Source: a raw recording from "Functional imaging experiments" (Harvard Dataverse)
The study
The authors use two-photon imaging to record mushroom body output neurons (MBON03, MBON04 or MBON22) in 27 tethered adult Drosophila, over five 5-minute trials per fly. Single- or group-housed flies are inferred from file labels; in some experiments a freely moving second fly is introduced.

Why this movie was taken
It is one of many recordings, not chosen for what it shows. This head-fixed female on an air-supported ball was single-housed and never given a second fly (inferred from "iso-alone"). This is epoch 4 of 5, 1 h after epoch 3; epoch 1 is the fly's control. There is no timed stimulus, and walking is not shown. Three panels show one single-plane field of MBON22 (MBON-calyx) neurites: top, GCaMP6s (green, calcium); middle, GCaMP6s dF/F (black 0 or less to pale yellow 1 or more; F0 is each pixel's 20th percentile in this movie, with dim pixels damped); bottom, tdTomato (magenta, calcium-insensitive). 300 frames, 1.00 s apart, each the mean of 8 raw frames; 0.386 µm/pixel; orientation unknown. Aligned on tdTomato, smoothed, exposed edges filled by reflection. Focal drift, deformation and bleaching are uncorrected, so changes shared with tdTomato may not be calcium. The authors excluded the first minute because scan onset appeared to affect fluorescence.

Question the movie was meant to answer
Does MBON22 calcium change over five minutes in a fly kept alone, when and where, and is any change absent from tdTomato?

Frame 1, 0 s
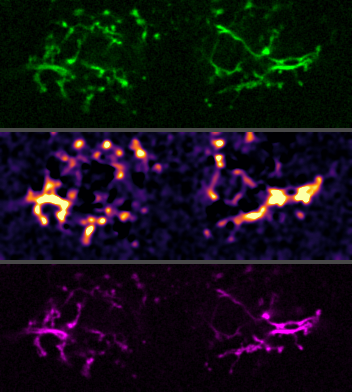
MBON22 is a mushroom body output neuron whose dendrites spread through the calyx. There, projection neurons bring mainly olfactory input to Kenyon cell dendrites, and Kenyon cells also make output synapses. MBON22 can therefore pool Kenyon cell activity close to where sensory information enters the mushroom body. The two separate arbors, with thick branches giving off thin, knobbed twigs, are probably dendrites in the left and right calyces cut by one optical plane, so the apparent gaps may be branches passing out of focus.

When depolarization or synaptic receptors let calcium in, GCaMP6s brightens over hundreds of milliseconds and fades over a second or more. One frame per second can therefore follow slow shifts in activity but not single spikes. With no companion and no timed stimulus, the recording probes spontaneous or state-dependent activity in an isolated fly.

At the outset, GCaMP6s in both arbors is well above its later low level, with dF/F reaching 1 or more along the thick branches and in scattered knobs, while other clearly labelled neurites stay near baseline. High calcium is one explanation. However, the strongest branches are also bright in tdTomato, and this is scan onset, so focal position or an onset effect could contribute.

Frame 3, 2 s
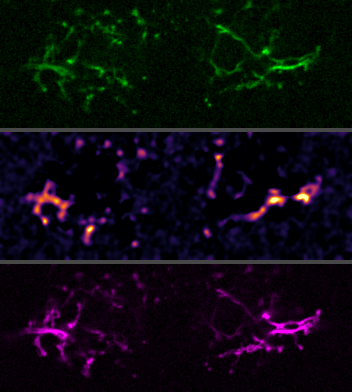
Calcium in MBON22 is probably falling quickly in both arbors. In two seconds GCaMP6s loses nearly 40% in the thick branches on the outer (lateral) side of each arbor and about 45% in the finer neurites nearer the midline, which now lie below their own F0. tdTomato falls only about 3% and 11% in the same neurites, and the slice of dendrite stays the same. Loss of focus therefore cannot explain most of the fall, so my earlier caution about focus now applies less to the dimming itself.

The speed suits calcium being pumped out after an input has ended, slowed by the release of calcium from GCaMP6s. The two sides fall together, which suggests a shared cause: a change in brain state, a fading response to the laser switching on, or a scan-onset effect on GCaMP6s itself. GCaMP6s also drops in the first seconds of this fly's other recordings, which favours an effect of scan onset over a chance spontaneous event, but does not show whether it acts through calcium.

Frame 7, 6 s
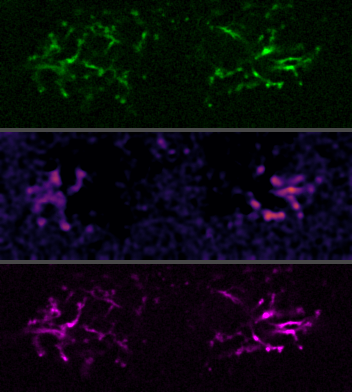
The brain, and the MBON22 arbors with it, has most likely moved along the optical axis. Between 5 and 6 s both calyces present a different slice of dendrite: in tdTomato the thin loop disappears, some thick branches fade, and new twigs and knobs come into view. Neurites cannot remodel like this in a second. A body movement tugging on the brain is a plausible cause, but the fly's behaviour is not shown. The accompanying local drop in dF/F therefore cannot be read as calcium leaving the cell.

Before the shift, while the slice was still stable, the two sets of neurites parted. Medial GCaMP6s kept falling and by 4 s was less than half of its level at scan start, with tdTomato down only about 15%. Lateral GCaMP6s instead rebounded by about a third between 3 and 4 s, equally on both sides and without matching tdTomato brightening, then eased at 5 s. That is probably a brief shared calcium fluctuation on top of the opening decline. If the new plane persists, F0 will come mainly from it, so the high early dF/F may partly mark branches that later leave focus.

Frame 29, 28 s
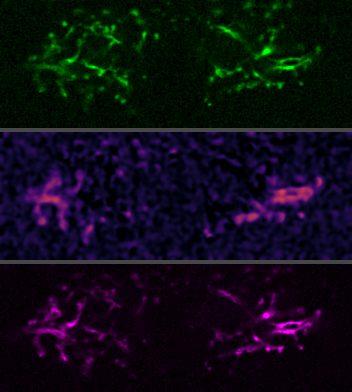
Calcium in the lateral dendrites of both MBON22 arbors probably rose and then eased. Lateral GCaMP6s reached a one-second peak at 12 s, nearly half above its 6–7 s level, and a broader high at 17–20 s about a third above it, then fell to near the starting level by 22–28 s. A small shift of the brain toward its opening slice adds to the 12 s peak, since tdTomato brightens slightly there. The 17–20 s high comes with nearly flat tdTomato, so focus explains it poorly. The thin loop came and went, so the slice I expected might persist at 6 s did not fully hold.

The medial neurites followed a different course. They stayed below F0 until about 23 s, yet their GCaMP6s climbed steadily, by about half between 6 and 28 s, while their tdTomato stayed level. A similar recovery follows scan onset in this fly's other recordings, so slow recovery from the opening fall is the simplest reading, and this interval lies within the minute the authors excluded. The faster lateral swing does not follow that recovery, so the two sets of neurites are probably driven separately.

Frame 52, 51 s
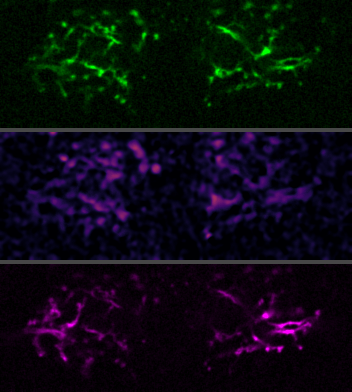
Lateral dendrites in both MBON22 arbors probably went through another calcium rise and fall, so the swing I described at 28 s was not a single decay after scan onset. dF/F was low at 32 s, high on both sides at 36 s, still raised at 40–43 s, then fell through 47 s to near baseline by 51 s. tdTomato in the same branches stayed nearly constant, although small shape changes at 43 s suggest a slight focal shift.

The medial neurites again differed: they stayed near or below F0 at 36–43 s, but by 51 s their GCaMP6s was modestly above it without matching tdTomato brightening. A matched change on both sides suggests shared drive, perhaps a brain-state signal or common Kenyon cell input reaching different calyx regions at different times. Small tilts remain possible, but the nearly unchanged tdTomato makes them a weaker explanation. All of this still falls within the excluded first minute.

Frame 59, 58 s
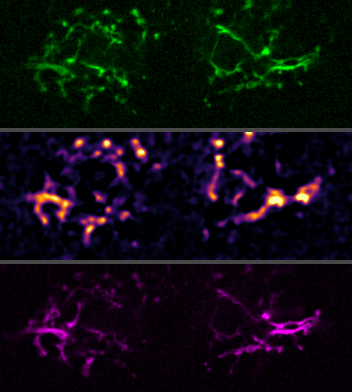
The brain most likely shifted along the optical axis again between 57 and 58 s, bringing different MBON22 dendrites into focus. dF/F jumps to 1 or more in lateral branches and scattered knobs on both sides, while nearby neurites drop below F0. In tdTomato the thin loop returns, the paired lateral branches change shape and brighten, and separate knobs merge into a line. Across the lateral branches GCaMP6s and tdTomato both brighten by about a fifth, so the jump is displacement with no sign of added calcium. A weaker shift lasting one frame at 53 s was partly different: lateral GCaMP6s rose about 30% and tdTomato only about 5%, so a brief calcium rise may have accompanied it.

Between these shifts, from 54 to 57 s, both arbors were diffusely a little above F0, with no clear calcium event.

The lateral-high, medial-low pattern resembles the swings I attributed to calcium at 28 and 51 s. However, even this complete change of slice raises lateral GCaMP6s by only about a fifth, against about a half in the rise from 32 to 36 s, when tdTomato barely changed. Focal shift is therefore a poor explanation for those swings.

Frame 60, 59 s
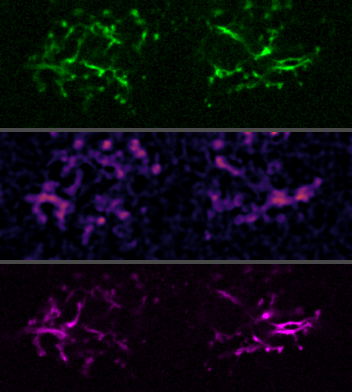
The brain most likely sprang back along the optical axis, returning the MBON22 dendrites toward the slice held before 58 s. In tdTomato the thin loop fades, the paired lateral branches separate more clearly, and the merged line breaks back into knobs. The fall in lateral dF/F from 1 or more to about half that need not be calcium leaving the cell, since lateral GCaMP6s and tdTomato both dim, by about 14% and 9%. The quick reversal supports my reading of 58 s as a brief displacement. A transient tug from a body movement would fit, though behaviour is not shown.

What remains is a moderate, more even elevation, with several medial neurites that were below F0 at 58 s now slightly above it. Their tdTomato brightens by the same tenth or so as their GCaMP6s, so they are coming back into focus rather than gaining calcium. Both arbors are close to the level they held at 54–57 s, so the movement itself left no visible calcium rise.

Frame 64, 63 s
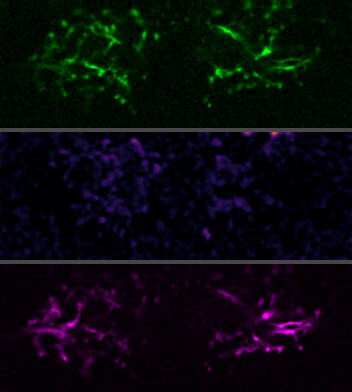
Calcium in the lateral dendrites of both MBON22 arbors probably began to fall steeply. With the usual slice restored by 60 s, lateral GCaMP6s held its earlier level through 61 s, then lost nearly 30% by 63 s, equally on both sides, leaving those branches at or below F0. tdTomato kept the same branches at the same brightness, so defocus is a poor explanation. The pace suits GCaMP6s decay as calcium is cleared after input wanes.

The medial neurites eased by only about 7% and stayed slightly above F0. The fall therefore belongs to one set of neurites, matched across the two sides, and is not the end of an arbor-wide rise. A shared input to the lateral dendrites that has been withdrawn would fit. The excluded first minute has now passed, so scan onset is a less likely cause.

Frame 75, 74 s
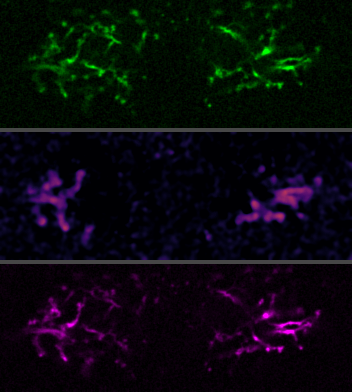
Calcium in the lateral dendrites of both MBON22 arbors most likely sank to a deep low and then rebounded. Lateral GCaMP6s kept falling until 65 s, to less than half of its 60–61 s level and the lowest yet, stayed there for about five seconds, then more than doubled from 70 to 74 s on both sides. The dF/F map shows black at or below F0 and so hides how deep the low was. tdTomato in the same branches stayed within about a tenth on either side of it, so this loss and return of calcium is far larger than focus can explain.

The brain shifted briefly at 68 s: tdTomato branches changed shape and brightened, and scattered knobs flared in dF/F, both reversing by 70 s. Lateral GCaMP6s stayed proportionally just as low during it, so a change of slice does not by itself create a lateral calcium rise. The rebound began about two seconds after it.

Medial neurites dimmed by nearly a fifth between 65 and 70 s and were low again at 74 s as the lateral ones recovered. The active branches closely match those with strong tdTomato relative to GCaMP6s. They may share synaptic drive across both calyces, or belong to another neuron labelled alongside MBON22; both are guesses.

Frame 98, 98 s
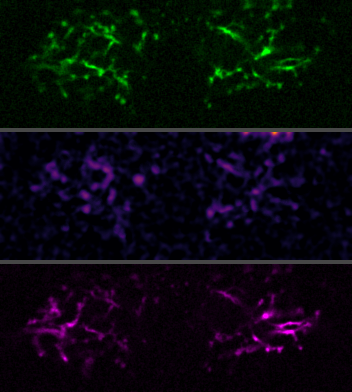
Calcium in the lateral dendrites of both MBON22 arbors most likely kept pulsing before it dropped. Lateral GCaMP6s peaked at 75 s, dipped at 77 s, rose again at 79 s, held until 83 s, fell by about a quarter at 85 s and recovered at 89–91 s. It eased slightly, was still raised at 97 s, and then dropped by about a fifth in one second, on both sides. tdTomato shows nearly the same branches at similar brightness throughout, so defocus explains these changes poorly. Intermittent drive with sharp ends fits better than one long rise draining slowly, and the last step is quick enough for GCaMP6s simply following calcium being cleared.

Medial neurites went the other way over the interval, from a low of about three quarters of their usual GCaMP6s at 75 s, as the lateral dendrites peaked, to modestly above F0 at 90–98 s, without matching tdTomato brightening. This resembles the end of the swing at 51 s. Region-specific Kenyon cell input or a second labelled neuron could produce the difference. The flare along the field edge at 98 s is probably unreliable because exposed edges are filled.

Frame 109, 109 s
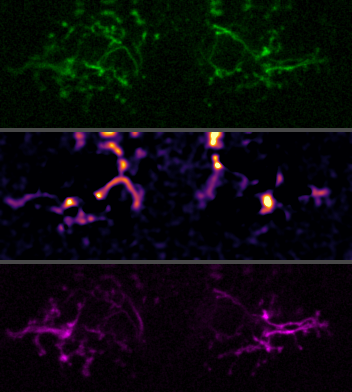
The brain has most likely moved along the optical axis by 109 s, replacing much of the MBON22 dendritic slice seen at 107 s. Long arched neurites enter both arbors, the lateral branches lengthen and join differently, and many medial knobs fade, in tdTomato as well as GCaMP6s. The dF/F of 1 or more along one arch and in scattered spots mainly marks neurites that were rarely in this plane when F0 was set. Over the usual neurites GCaMP6s falls along with tdTomato, so there is no sign of a calcium surge, although one confined to the new neurites could be hidden. A smaller shift at 103 s had largely reversed by 105 s.

Before that, calcium probably dipped in both sets of neurites. Lateral GCaMP6s, already low at 99–102 s, fell by a further quarter to 105 s and was back at 106 s. Medial GCaMP6s fell by nearly a fifth between 100 and 104 s and returned by 107 s. tdTomato at 104–105 s was close to its earlier level, so most of this is not focus. No lateral calcium rise is evident in the whole interval.

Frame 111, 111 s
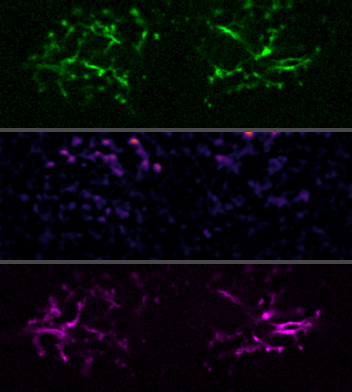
The brain most likely settled back along the optical axis over about two seconds, returning the MBON22 dendrites to a slice much like the usual one. In tdTomato the long arched neurites are largely gone by 110 s, while the lateral branches shorten and, by 111 s, separate again into distinct strands on both sides. The loss of dF/F along the arches is therefore those neurites leaving focus, not calcium being cleared. This supports my 109 s reading of a temporary displacement, probably a tug from a body movement, with a slower return than the one-second recoil at 59 s.

Once the slice is restored, most of both arbors lies near F0, so no large calcium rise outlasted the movement, though a brief one could have decayed unseen. Modest GCaMP6s elevation remains in knobs and twigs, mainly along one edge of one arbor. It may be weak residual calcium or focus still settling.

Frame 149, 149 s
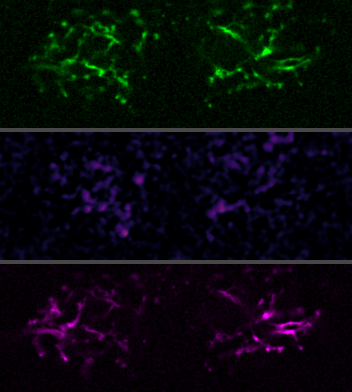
Calcium in the lateral MBON22 dendrites probably rose only slightly, and the brighter events later in this interval are small displacements of the brain. Lateral GCaMP6s climbed by about a quarter between 112–114 s and 119–127 s, on both sides, while tdTomato was the same at both times, so a weak calcium rise there is plausible. It had lapsed by 131 s and returned only partly.

The strong lateral dF/F at 136 and 143 s is different. At both moments tdTomato in the same branches brightens by about as much as GCaMP6s, roughly a tenth to a sixth, knobs along one edge flare and the thin loop stands out, as in earlier focal shifts. These flashes carry no evidence of calcium entry. They are also far smaller than the doubling of lateral GCaMP6s from 70 to 74 s, so they do not cast doubt on the 74–89 s elevation.

By 149 s the slice closely matches that of 111 s, lateral dendrites lie near F0 and medial neurites on both sides are slightly above it. That is quiet, low-level activity rather than the end of another swing.

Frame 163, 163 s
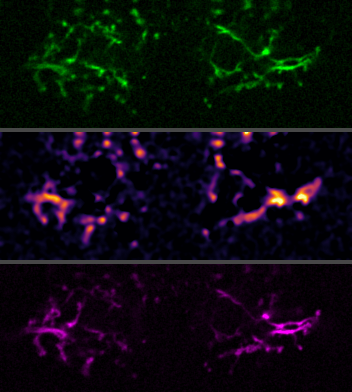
The brain has most likely moved along the optical axis by 163 s, so much of the bright dF/F in the lateral MBON22 dendrites comes from a change of slice. In tdTomato the thin loop and a long branch leading to the thick junction come into view in one arbor, branches in the other change shape, and medial knobs fade. Lateral GCaMP6s nevertheless rises about 40% above its 159–162 s level and tdTomato only about 20%. Earlier displacements raised GCaMP6s no more than tdTomato, so a modest movement-linked calcium rise is probably mixed in.

A weaker version at 154 s was gone by 156 s and was mainly displacement: tdTomato brightened by about 12% and GCaMP6s by about 20%. Shifts of this kind can imitate regional calcium in dF/F, but tdTomato reveals them. They do not account for the two- to threefold lateral change between 65 and 75 s, when tdTomato stayed within about a tenth.

Otherwise, from 149 to 161 s both arbors stayed near or slightly above F0, indicating no large spontaneous calcium event.

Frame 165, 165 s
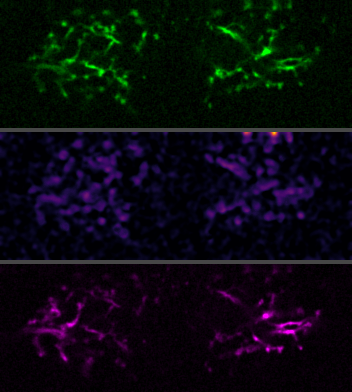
The brain most likely sprang back along the optical axis between 164 and 165 s, returning the MBON22 dendrites to near their usual slice. In tdTomato the thin loop fades out and the long branch to the thick junction breaks up. Lateral GCaMP6s and tdTomato both dim by about an eighth at that step, so the disappearance of the strong lateral dF/F is mainly refocusing, as at 59 s. From 163 to 164 s the slice was already partly settling, and lateral GCaMP6s fell only slightly more than tdTomato, too little to show calcium clearing.

By 165 s both arbors are modestly above F0. Lateral GCaMP6s is about a tenth above its level at 161–162 s in a slice with nearly the same tdTomato, so a weak lateral calcium rise probably began with the movement and outlasts it. The medial increase is smaller, and much of it is shared with tdTomato.

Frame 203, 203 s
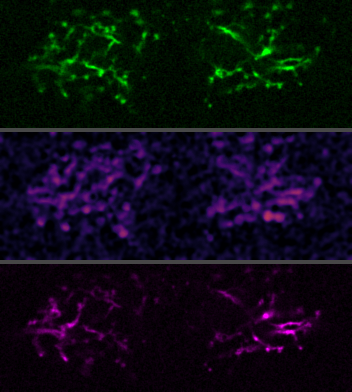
Calcium in the lateral dendrites of both MBON22 arbors probably rose from a low and then held. Lateral GCaMP6s fell by about a third from 165 to 170 s, stayed low, and reached its lowest in this interval at 182–183 s. It climbed by well over half by 187–188 s, relapsed at 189–190 s, and from 192 to 203 s held a moderate, fairly steady level. The relapse coincides with a slight focal change, yet GCaMP6s dimmed while lateral tdTomato did not, so calcium probably fell too. tdTomato in the lateral branches changed little overall, and the two sides moved together. Shared drive, perhaps a state-dependent increase in Kenyon cell output, is a plausible cause.

Medial neurites changed much less. They rose briefly around 184–187 s, eased by about a tenth at 189–190 s, and at 203 s were little above their 184 s level. The impression at 203 s of a rise across the whole slice is therefore partly misleading: from about 183 s the space outside the neurites brightened in both GCaMP6s and tdTomato, so part of the diffuse dF/F is background rather than calcium.

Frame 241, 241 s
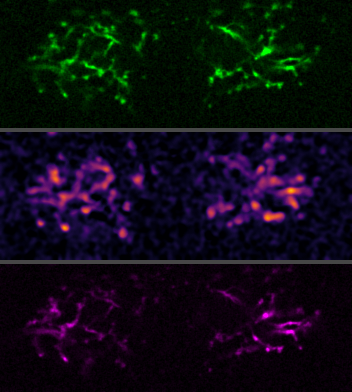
Calcium in the lateral dendrites of both MBON22 arbors most likely swung up and down repeatedly. From its moderate level at 203–206 s, lateral GCaMP6s rose by about half to a peak at 212 s, was still raised at 216 s, and fell back to F0 by 222 s, little more than half of the peak. Smaller peaks followed at about 228, 233 and 238 s, and it was high again at 241 s. The two sides changed together while the main tdTomato branches kept the same shape and nearly the same brightness, which favours shared drive, perhaps fluctuating Kenyon cell output or brain state. The intervals between peaks, about 5 to 16 s, are too irregular to call a rhythm.

Medial neurites stayed within about a tenth of a steady, modestly raised level, including at the lateral peak of 212 s and the lateral low of 222 s. Strict alternation between the two regions is therefore excluded; large lateral swings ride beside a nearly constant medial level. A bright background shared with tdTomato still inflates the diffuse dF/F.

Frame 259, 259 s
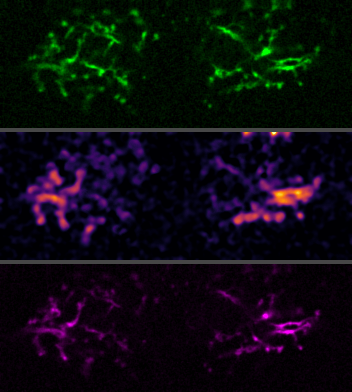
Calcium in the lateral dendrites of both MBON22 arbors most likely kept pulsing and rose strongly just before the brain moved. Lateral GCaMP6s eased from 241 to about 245 s, peaked again at 248 s, dipped at 253 s, then climbed by more than a third to 256–257 s. tdTomato kept the same branches at the same brightness through 257 s, so this last rise is calcium and not the start of the displacement. Medial neurites, steady until about 252 s, dimmed by about 15% just as the lateral ones peaked. The faint dF/F in both regions at 253 s is partly a fall in background shared with tdTomato.

By 259 s the slice has changed: in tdTomato the paired lateral branches brighten and close into a loop, and a short neurite appears at the other arbor's edge. From 258 to 259 s lateral GCaMP6s and tdTomato rise together, by about an eighth, so the extra intensity is displacement on top of calcium that was already high. The flare at the field edge is unreliable.

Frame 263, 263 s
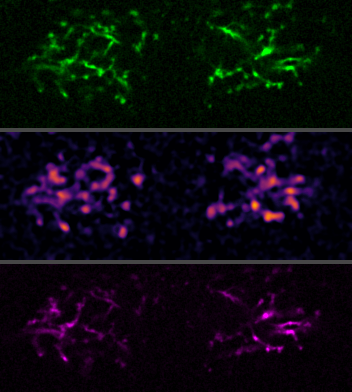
Calcium in the MBON22 dendrites probably returned toward its earlier balance after the brain recoiled along the optical axis. From 259 to 260 s the paired lateral branches open out of their loop in tdTomato and their intense dF/F drops, so much of that fall is refocusing. With the slice restored, lateral GCaMP6s stays below its 256–257 s peak but is still well above F0, drifting up only about 5% from 261 to 263 s on both sides.

Medial GCaMP6s, which had dipped at 256–257 s, is back by 261–263 s to about the level it held before that dip, with tdTomato unchanged over the last seconds. The spread of dF/F into medial neurites and the thick junction is therefore mainly this recovery, not a new surge across both arbors. It needs no movement-linked input, although a weak one could be hidden. The hottest knobs remain uncertain, since a few are also sharper in tdTomato.

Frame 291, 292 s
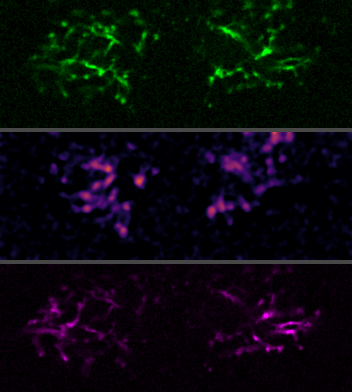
Calcium in the lateral dendrites of both MBON22 arbors most likely fluctuated and then fell steeply, while medial dendrites stayed moderately raised. Lateral GCaMP6s dipped by about a fifth at 267–268 s and again at 278 s, recovered each time, and was high on both sides at 283 s. It weakened by 287 s and by 291–292 s had lost about 40%, ending slightly below F0. tdTomato in the lateral branches kept its shape and brightness, so defocus explains this poorly. Medial GCaMP6s changed by only a few percent over the same fall.

This is low calcium rather than silence: the lateral level is still about one and a half times that at 65–67 s. The fairly sharp, mirrored boundary also follows the difference in labelling I noted at 74 s. Lateral neurites have about a third of the GCaMP6s-to-tdTomato ratio of medial ones, with few intermediate. Separate neurons with intermingled territories would explain both facts, so that reading now seems at least as likely as Kenyon cell drive being withdrawn from one region of a single neuron. A lower resting calcium in one region could also lower the ratio. The modest, more diffuse elevation at 272 s is partly background.

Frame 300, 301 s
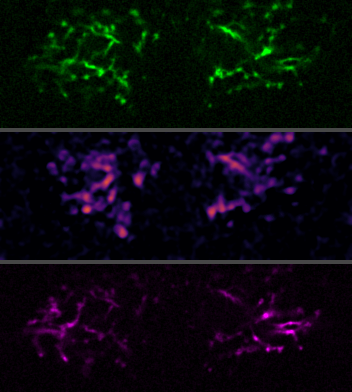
Medial dendrites in both MBON22 arbors most likely kept a moderately raised GCaMP6s level to the end of the recording, while lateral dendrites stayed low. From 292 to 301 s medial GCaMP6s varied by only a few percent. Lateral GCaMP6s stayed near or below F0 apart from a bump at 297 s, when the brain shifted for about a second and tdTomato brightened by as much. Otherwise tdTomato kept the same branches and brightness.

A level held for nine seconds outlasts GCaMP6s decay, so it could mean continuing calcium entry, for example from tonic Kenyon cell drive. However, medial GCaMP6s has climbed slowly since the first seconds while tdTomato faded, and its ratio to tdTomato climbs in this fly's other recordings too. A gradual recovery of the indicator or of resting calcium under the laser is therefore an equally good explanation.

Overall, lateral calcium in this isolated fly probably fluctuates spontaneously, by up to about threefold and in step on the two sides, beside a slowly changing medial level. Brain movement added the brightest, briefest flashes. Neither isolation nor the earlier epochs can be named as the cause.

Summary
MBON22 dendrites in the calyx can pool Kenyon cell output, and GCaMP6s reports their calcium over seconds. The two arbors are probably the left and right calyces; "lateral" here means away from the midline between them. Each arbor contains two sets of neurites with different courses. Lateral calcium swung repeatedly without any timed stimulus, in step on both sides. After the excluded first minute it fell to less than half by 65 s, stayed low until 70 s and rebounded about threefold by 75 s. It pulsed until 97 s, was mostly low to 183 s, then rose to peaks at 212, 228, 233, 238, 248 and 256–257 s, and fell by about 40% from 283 to 291 s. Medial GCaMP6s roughly halved within four seconds of scan start, recovered over the first minute, dipped modestly, and crept upward to the end.

The brain also shifted along the optical axis, notably at 6, 58, 68, 109, 163 and 259 s, changing which dendrites were in focus. These shifts explain the brightest flashes, including those at 136 and 143 s, but usually raise GCaMP6s and tdTomato together.

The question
Yes for change; the cause remains open. MBON22 calcium very probably changes over the five minutes, mostly in lateral dendrites, with swings absent from tdTomato. The strongest comparison is 65–67 versus 75 s: lateral GCaMP6s triples on both sides while tdTomato stays within about a tenth. The changes from 205 to 212 to 222 s and from 283 to 291 s are also clean. By contrast, 58, 109, 136 and 143 s mainly show changed focus. The opening fall recurs in this fly's other recordings, including epoch 1, and the upward drift of medial GCaMP6s relative to tdTomato does too, so both may be effects of scanning. Lateral swings of similar kind also occur in epoch 1, so nothing here is specific to this epoch, and without other flies no effect of isolation can be inferred.

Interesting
1. Lateral and medial neurites differ in calcium and in labelling. After slow trends are removed they are nearly uncorrelated (about 0.1), and the GCaMP6s-to-tdTomato ratio is about threefold lower laterally, with few intermediate values. The same division appears in all five recordings of this fly. Two neurons per arbor would explain this. One MBON22 is described per adult hemisphere [PMC4273437], although larvae have two calyx output neurons per side [PMC10225628]. Regional drive and lower resting calcium within one neuron remain possible. Confidence is high in the difference and low in its cause. Single-cell labelling with volumetric imaging would test it.

2. Lateral dendrites on the two sides rise and fall together second by second (correlation about 0.97 in stable frames). Common motion cannot produce this, because tdTomato is steady and medial neurites do not share it. Common brain-state input, coupling, or one neuron reaching both sides could. Confidence in the synchrony is high. Silencing Kenyon cells, and labelling the left and right neurons separately, would test the cause.

3. Movement may occasionally bring calcium with it. At 163 s lateral GCaMP6s rose about twice as much as tdTomato, but at 58, 68, 136 and 143 s it rose no more. Confidence is low. Simultaneous recording of walking, grooming and proboscis movements, with volumetric imaging, would settle it.

